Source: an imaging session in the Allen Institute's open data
# A motor cortex neuron that was busy at rest and quiet in the task

A mouse was offered water for raising the activity of one neuron in its motor cortex. The neuron looked like an easy choice. While the mouse sat with no task, the cell was active almost without pause, enough to have won nearly any trial in about a second. During the task it fell to little more than a third of that brightness, and only twice returned to its resting level for long.

The other recorded cells did not share this fall, and they did not follow the neuron's bursts. They followed what the bursts brought about: an approaching spout, licking and water. One of them marked the arrival of water to within about 50 milliseconds. In this session, the cell that earned the reward and the cells that registered it seemed to be linked mainly through the outside world.

## The circuit and the task

Layer 2/3 of primary motor cortex combines input from sensory cortex, frontal cortex and thalamus, and passes it to the deeper layers that send commands out of the cortex. Its excitatory neurons also excite one another and share local inhibition. A brain-computer interface tests whether this network can find one arbitrary member and turn it up.

The mouse was a ten-month-old, head-fixed male whose excitatory neurons made the calcium indicator GCaMP6s, which brightens when a cell fires. Twenty-three hand-picked cells, 125 micrometres deep in a field about 0.8 millimetres wide, were imaged 19 times a second. Brightness is measured above the detector's dark level, and response sizes are percentages of each cell's baseline.

One cell, the conditioned neuron, controlled a water spout. After a start tone, the spout stepped toward the mouth whenever the cell's fluorescence exceeded a threshold, faster the brighter the cell. If it made nine steps within ten seconds, the next lick released water. The recording covers four minutes of rest and, nine minutes later, a 25-minute block of 102 trials, of which 45 were rewarded. In the gap the mouse ran 23 trials without saved imaging, probably with a different cell in control, and won three.

The protocol also scheduled about 2.5 seconds of blue light after each trial. The fluorescence shows no sign of it, and the records establish neither its delivery nor whether any cells were light-sensitive. It remains a possible influence on events between trials.

Mice usually improve at this task within minutes. Daie and colleagues (bioRxiv preprint, 2026) found that the conditioned neuron's response roughly doubled over 40 trials while most surrounding cells changed little. That is the background. The measurements below come from one session in one mouse.

## 1. The conditioned neuron prefers rest

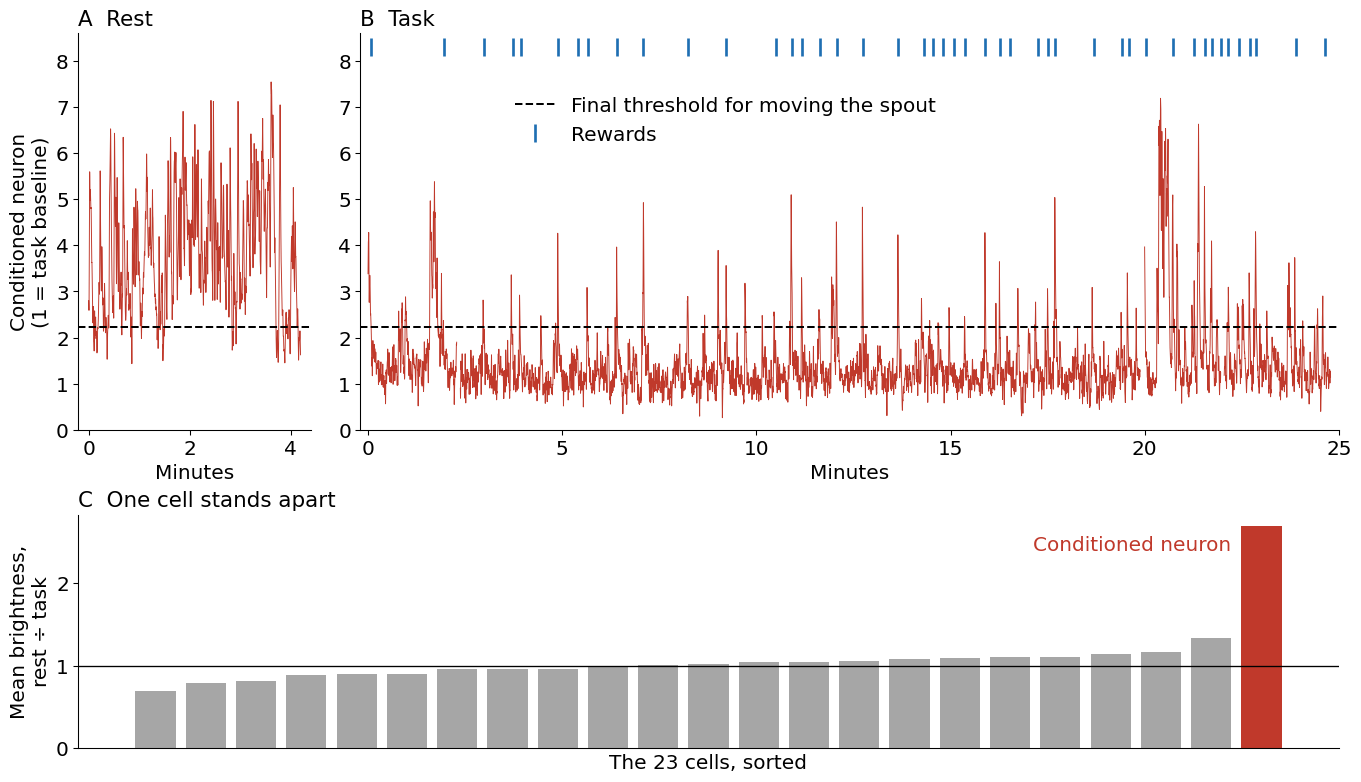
The conditioned neuron was 2.7 times as bright at rest as during the task. For the other 22 cells the same ratio had a median of 1.01 and ranged from 0.70 to 1.33. At rest the neuron produced about 16 bursts a minute, meaning distinct transients that peaked above the spout's final threshold. In the task it produced 3.6. It spent 89% of rest above that threshold, and 9% of the task.

Played through a model of the spout that reproduces 95% of real outcomes at the final settings, every ten-second stretch of resting activity earns a reward, in a median of 1.2 seconds. Real successes took a median of 6.5 seconds.

A cell slipping out of focus would also look dimmer, but this one could still reach its old level. It began the imaged block near its resting brightness and subsided within about six seconds. Twice it returned for a long spell, once for about 13 seconds early on and once for about 16 seconds near minute 20. It then averaged 2.6 and 3.7 times its usual task brightness, while the typical other cell was slightly dimmer than usual. Both spells followed a missed trial and contained no licks on the spout. Because the apparatus waits for the neuron to fall quiet, both delayed the next chance of water. Measured brain displacement explained only about 1% of the neuron's variation during the task.

The neuron was chosen after the rest period, perhaps because it was so active, and nothing shows that being conditioned is what quietened it. The likeliest explanation is that its drive depends on the animal's state. An alert mouse waiting for water may recruit inhibition that holds the cell down, or may give up a posture or a drowsy state that excites it. These are guesses, since no measure of arousal or body movement was available. Either way, this neuron's activity at rest was a poor guide to what it offered during the task.

## 2. Bursts decide trials, but noise moves the spout halfway

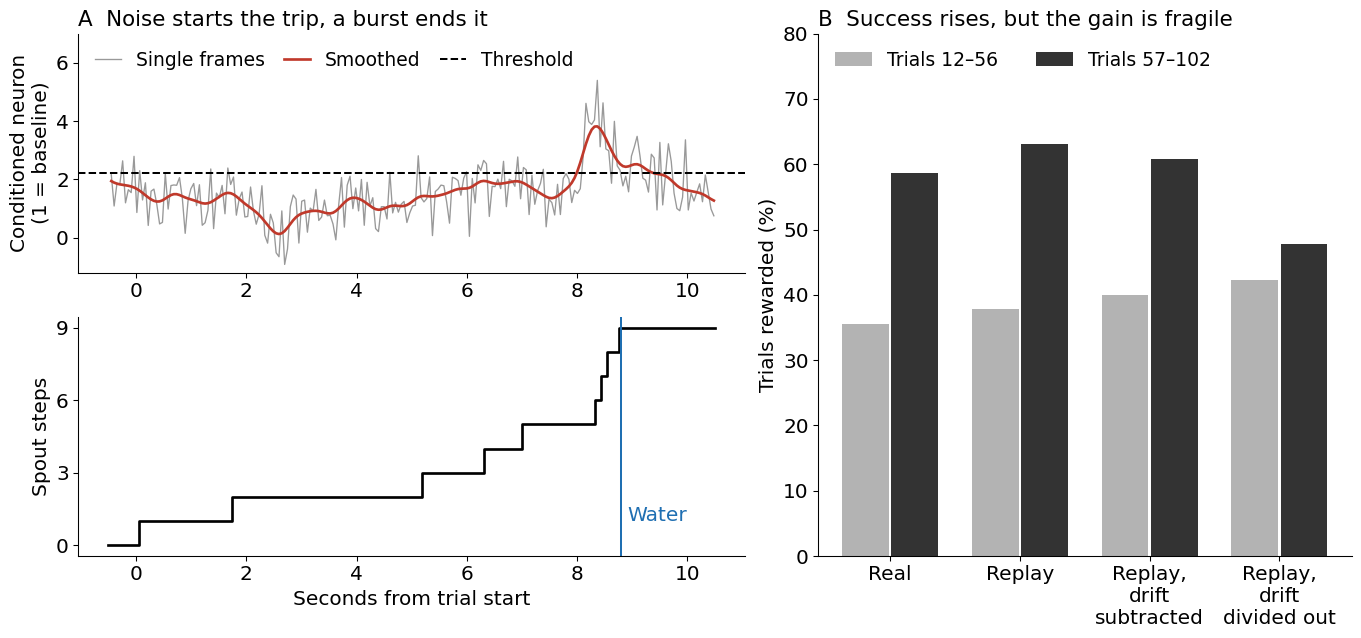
The conditioned neuron was the dimmest of the 23, and its outline was so large that it may include more than one source. The experimenters eased the task during the opening trials, lowering the threshold and raising the spout's sensitivity. From trial 12 onward the settings stayed fixed. The neuron's quiet level now lay less than two standard deviations of measurement noise below threshold, and about 4% of quiet frames crossed it.

As a result, the spout crept forward even when the cell did nothing detectable. In the 37 fixed-setting trials without a burst, it made a median of five of the nine steps. Quiet frames played back in random order also gave five steps, and almost never all nine. Overall, 61% of steps occurred while the neuron's smoothed signal was below threshold.

The bursts still decided the outcome, as the task intends. The mouse won 40 of 54 trials that contained one, and only 3 of the 37 that did not. A typical burst rose quickly and fell to half its height in a little under a second. Panel A shows a trial in which scattered steps take the spout past halfway and a burst finishes the trip.

This matters for the circuit's learning problem. The spout's motion is the mouse's running feedback about the chosen cell, and here much of that motion reported noise. A synaptic rule that strengthens whatever was active before the spout advanced would often have strengthened the wrong inputs. That may have slowed learning, though one session cannot test it.

## 3. The neuron recovers a little, without clear learning

Under fixed settings, success rose from 36% in the first 45 trials to 59% in the last 46 (p = 0.04). Leaving out the long late spell, the neuron's burst rate rose from 2.4 to 4.4 a minute (p = 0.002). Its mean brightness during trials rose by 12.5%, against a median change of −1.5% in the other cells. At first sight this is the selective learning that the task is known for.

Outside that spell, the bursts also favoured the times when they paid, at 4.6 a minute within trials against 1.9 between them. The neuron's real trace won 46 trials in the spout model, against about 40 with trial starts moved to arbitrary times. But the preference was already present in the first half, and the lull was deepest after water, so drinking may simply quieten the cell. From the first half to the second, bursts rose from 3.4 to 5.8 a minute within trials. They rose by a similar proportion between trials, although the 17 bursts there are too few to be sure.

Other results argue for caution. Successful trials became no faster, and a steady trend in success across trials was not significant. Two unconditioned cells also brightened by about as much, 11% and 14%.

The neuron's baseline, moreover, crept up by 7%, which counts for a lot so close to threshold. If that drift is treated as added light and subtracted, most of the improvement survives, at 40% to 61%. If it is treated as a change in optical gain and divided out, the improvement nearly vanishes, at 42% to 48% (panel B).

The rising baseline could itself be steady low-rate firing, so removing it may remove real learning. What the session supports is a modest rise in activity that left the cell far below its resting level. Reinforcement could have caused it. So could a mouse growing less thirsty and drifting back toward the state that this cell favours.

## 4. The neuron bursts alone

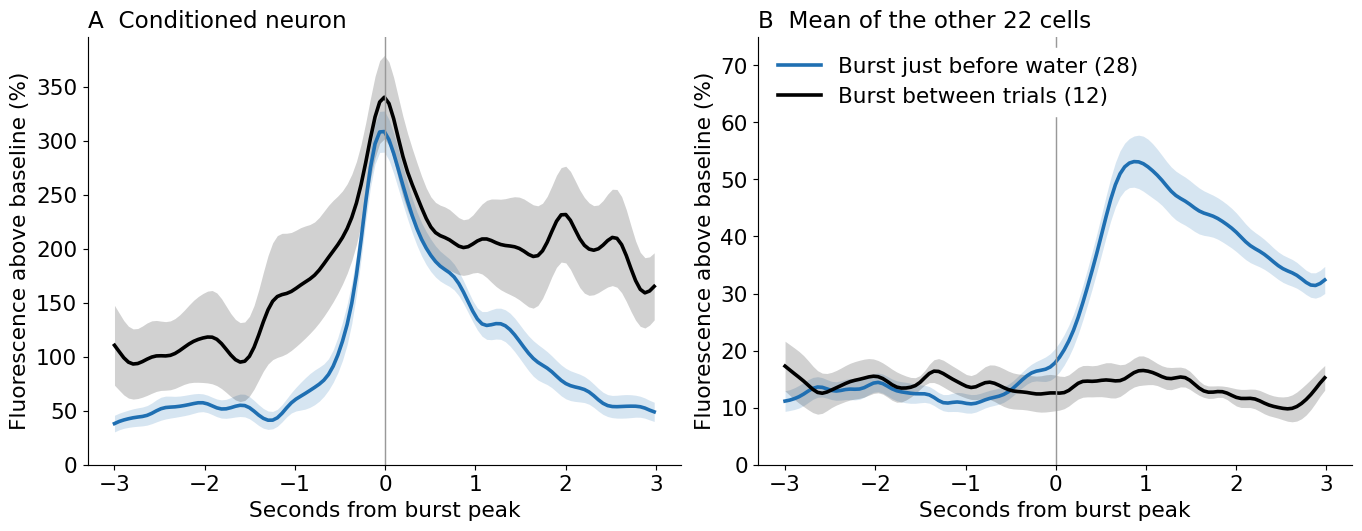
A mouse could solve the task by making a large movement that lights up much of motor cortex. Around rewards the recording seems to show just that. Across the 28 bursts that came just before water, the other cells brightened by an average of 23% of baseline. Their rise peaked at about 40% a second after the burst, with two water-responsive cells supplying half of it. Shading in the figure shows standard errors.

Bursts between trials separate cause from consequence, because they bring no water. Twelve such bursts, half of them from the two long spells, occurred at least three seconds from any lick. They peaked as high as the rewarded ones, yet the other cells changed by −3%, well within chance. Adding 18 lick-free bursts from within trials gave a change of +1%, and no single cell responded significantly. Across the whole task, the conditioned neuron's correlation with the other cells had a median of 0.07 and never exceeded 0.11.

The neuron's bursts are therefore not part of a general surge. They probably reflect inputs that few of these cells share. The population response that follows a successful burst most likely reflects sensation and movement of the whiskers, tongue and mouth. The neuron may well have close partners among the hundreds of cells that were not measured.

## 5. The end of a successful trial unfolds in order

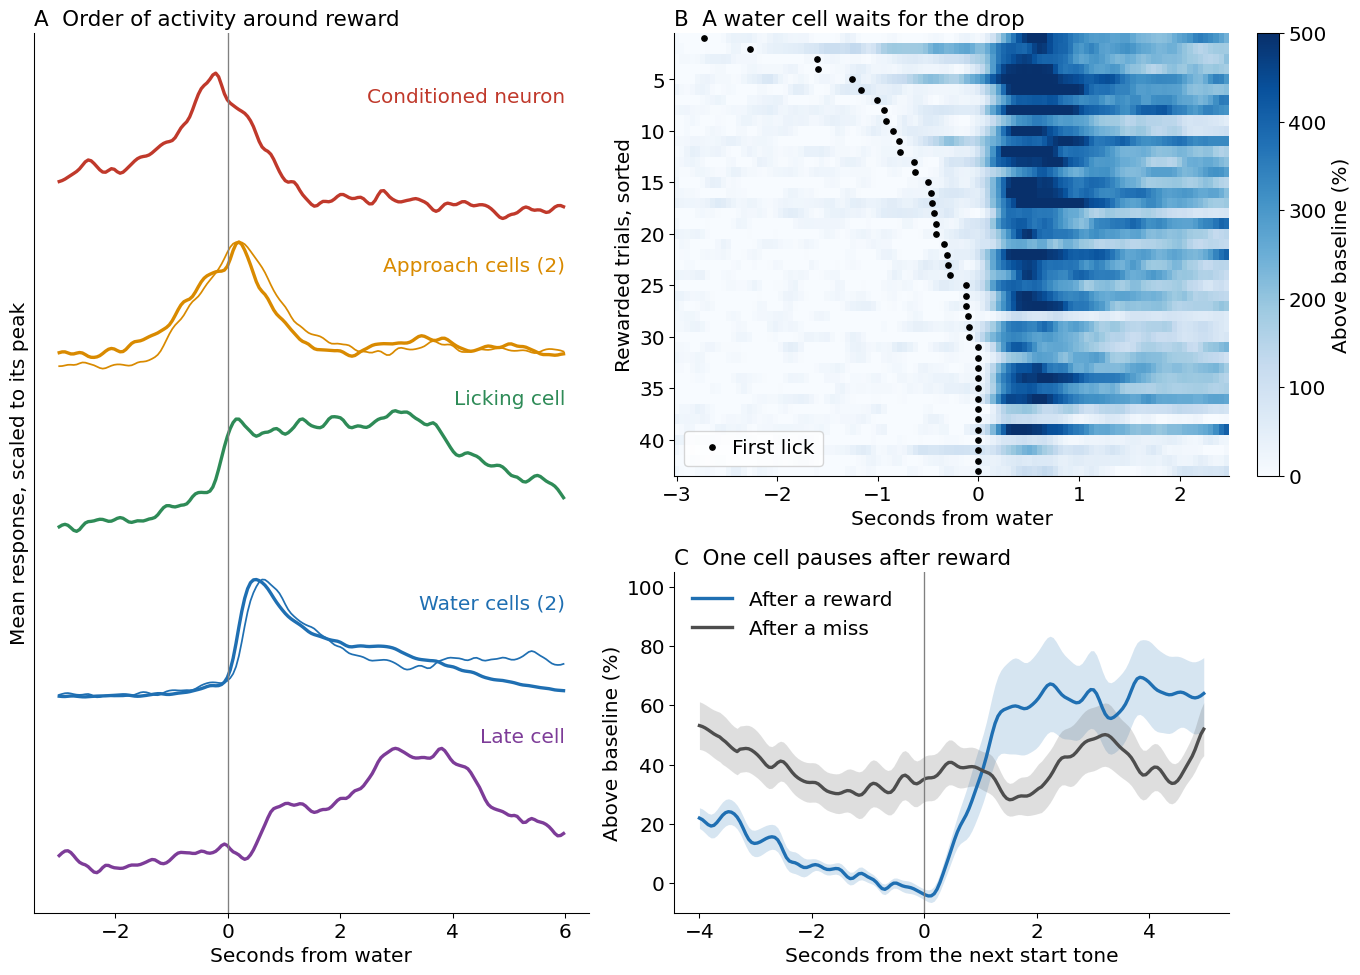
Seventeen of the 22 other cells brightened around reward, whereas only one responded to the start of a trial. Some of that breadth probably comes from the glow of surrounding axons and dendrites, since even the quietest cells rose by about 13%. Six cells kept a significant increase after a generous allowance for this shared signal, and further cells rose later in the drinking bout.

The clearest responses formed a sequence on average (panel A). The conditioned neuron reached half its peak about 0.9 seconds before water, a lead that the task itself enforces. Two approach cells rose at 0.7 and 0.6 seconds before water, too close to it or each other to be ranked. A licking cell rose about 0.15 seconds before water and stayed up for roughly four seconds. Two water cells rose 0.16 and 0.26 seconds after delivery. A late cell peaked at about three seconds, as licking wound down. The names describe timing and do not prove function.

The approach cells did not need water. They gave large responses on only 30–40% of rewards, and responded about as well to unrewarded licking. One also fired strongly after ten misses, and in nine of these the spout had made at least six steps. These cells probably follow the nearby spout or a movement that the mouse makes toward it.

The parts of the sequence aged differently. The licking cell's response fell from 169% in the first third of rewards to 72% in the last. Licks per reward also fell, from 30 to 22, but lick count did not account for the decline. The first water cell held steady, and a decline in the second was too variable to be certain. Fading thirst or novelty may act on some of these cells and spare others.

The sequence need not be a chain in which each cell triggers the next. Separate inputs for touch, tongue movement and drinking, arriving in the order that the task imposes, would produce it.

## 6. Two cells respond most when water arrives

Licking and reward are usually hard to separate. Here the mouse often began licking the spout before it had fully arrived, doing so on 31 of 45 rewarded trials and by up to almost three seconds.

The stronger water cell waited through those licks (panel B). It responded to 42 of the 43 rewards that were cleanly imaged. On trials with a large response, it reached half its peak a median of 0.19 seconds after the valve opened, with a standard deviation of 0.05 seconds, or about one imaging frame. Measured from the first lick, the scatter was 0.64 seconds. When water came slightly later after the spout's arrival, the response came later by the same amount.

The two water cells rose by a median of 345% and 233% after water. After 17 bouts of licking that yielded nothing, they rose by 14% and 29%. Most dry bouts were very short, however. Of nine with three or more licks, six drove the stronger cell to between a quarter and a half of its reward peak, so water is not its only trigger. The brain shifted by less than a micrometre on average during reward, too little to explain changes of this size.

The stronger cell's peak tended to be larger when the mouse had already been licking than when the first lick on the spout brought water: 430% against 240% (p = 0.03, in an unplanned comparison). Lick rates after delivery were the same. The second cell showed no such difference. One guess is that the first cell responds to the switch from probing to drinking, or that expectation primes its response. Taste, swallowing, vigorous lapping and the click of the valve all remain possible triggers.

The outcome, with the licking that it brings, was easy to read from very few cells. On held-out trials, the best cell alone told a reward from a timeout 95% of the time, and all 22 together reached 97%. Always guessing a miss would score 56%. Random sets of one, four and eight cells scored 66%, 76% and 86%. Without the two water cells and the licking cell, the remaining 19 managed less than 80%.

Reward responses in motor cortex are known from other work. Lee and colleagues (eLife, 2022) found them in both excitatory and inhibitory neurons during simple conditioning. This session shows how sharply timed such a response can be, and how unevenly it is spread across cells.

## 7. One cell falls quiet after water

The only cell that responded to the start of a trial was emerging from a pause. It was normally busy, with 6.3 calcium transients a minute. Between one and six seconds after water, its rate fell to 0.5 a minute. It stayed low until the next trial, then rose on average from baseline to 59% above it within one to three seconds of the tone. After a miss it kept firing, and the same tone barely changed it, from 33% to 37% (panel C). It fired just after the tone on about a third of trials, whichever outcome came before, so the rebound is largely a return to its usual activity.

The pause marks the previous outcome but need not be a memory, because after a reward the spout stays at the mouth until the next trial. The cell may be active whenever the mouse is waiting or trying, and be inhibited while it drinks or has the spout in reach. The rebound begins just after the tone and the spout's withdrawal, which suggests that one of them releases it. The tone usually came about seven seconds after water, however, so a pause that simply runs out cannot be excluded.

## What rest and task have in common

The other cells were about as weakly coupled at rest as in the task, with mean pairwise correlations of 0.11 and 0.12. Pairs that moved together in one condition tended to do so in the other, and the two patterns correlated at 0.30. That is a rough estimate, since the two halves of the rest period agreed at only 0.17, and shared background light may contribute. The two water cells correlated at 0.22 at rest and 0.47 in the task. The stronger one never produced a resting transient even half the size of its typical reward response. Their partnership seems to depend largely on a shared event.

This patch of cortex thus held two ingredients for learning: a neuron that could win trials, and cells that marked the water within a fraction of a second. Whether those signals reach the synapses that drive the conditioned neuron is unknown. The firmest result is the contrast between conditions: the cell that this mouse had to turn up was far quieter in the task than at rest.

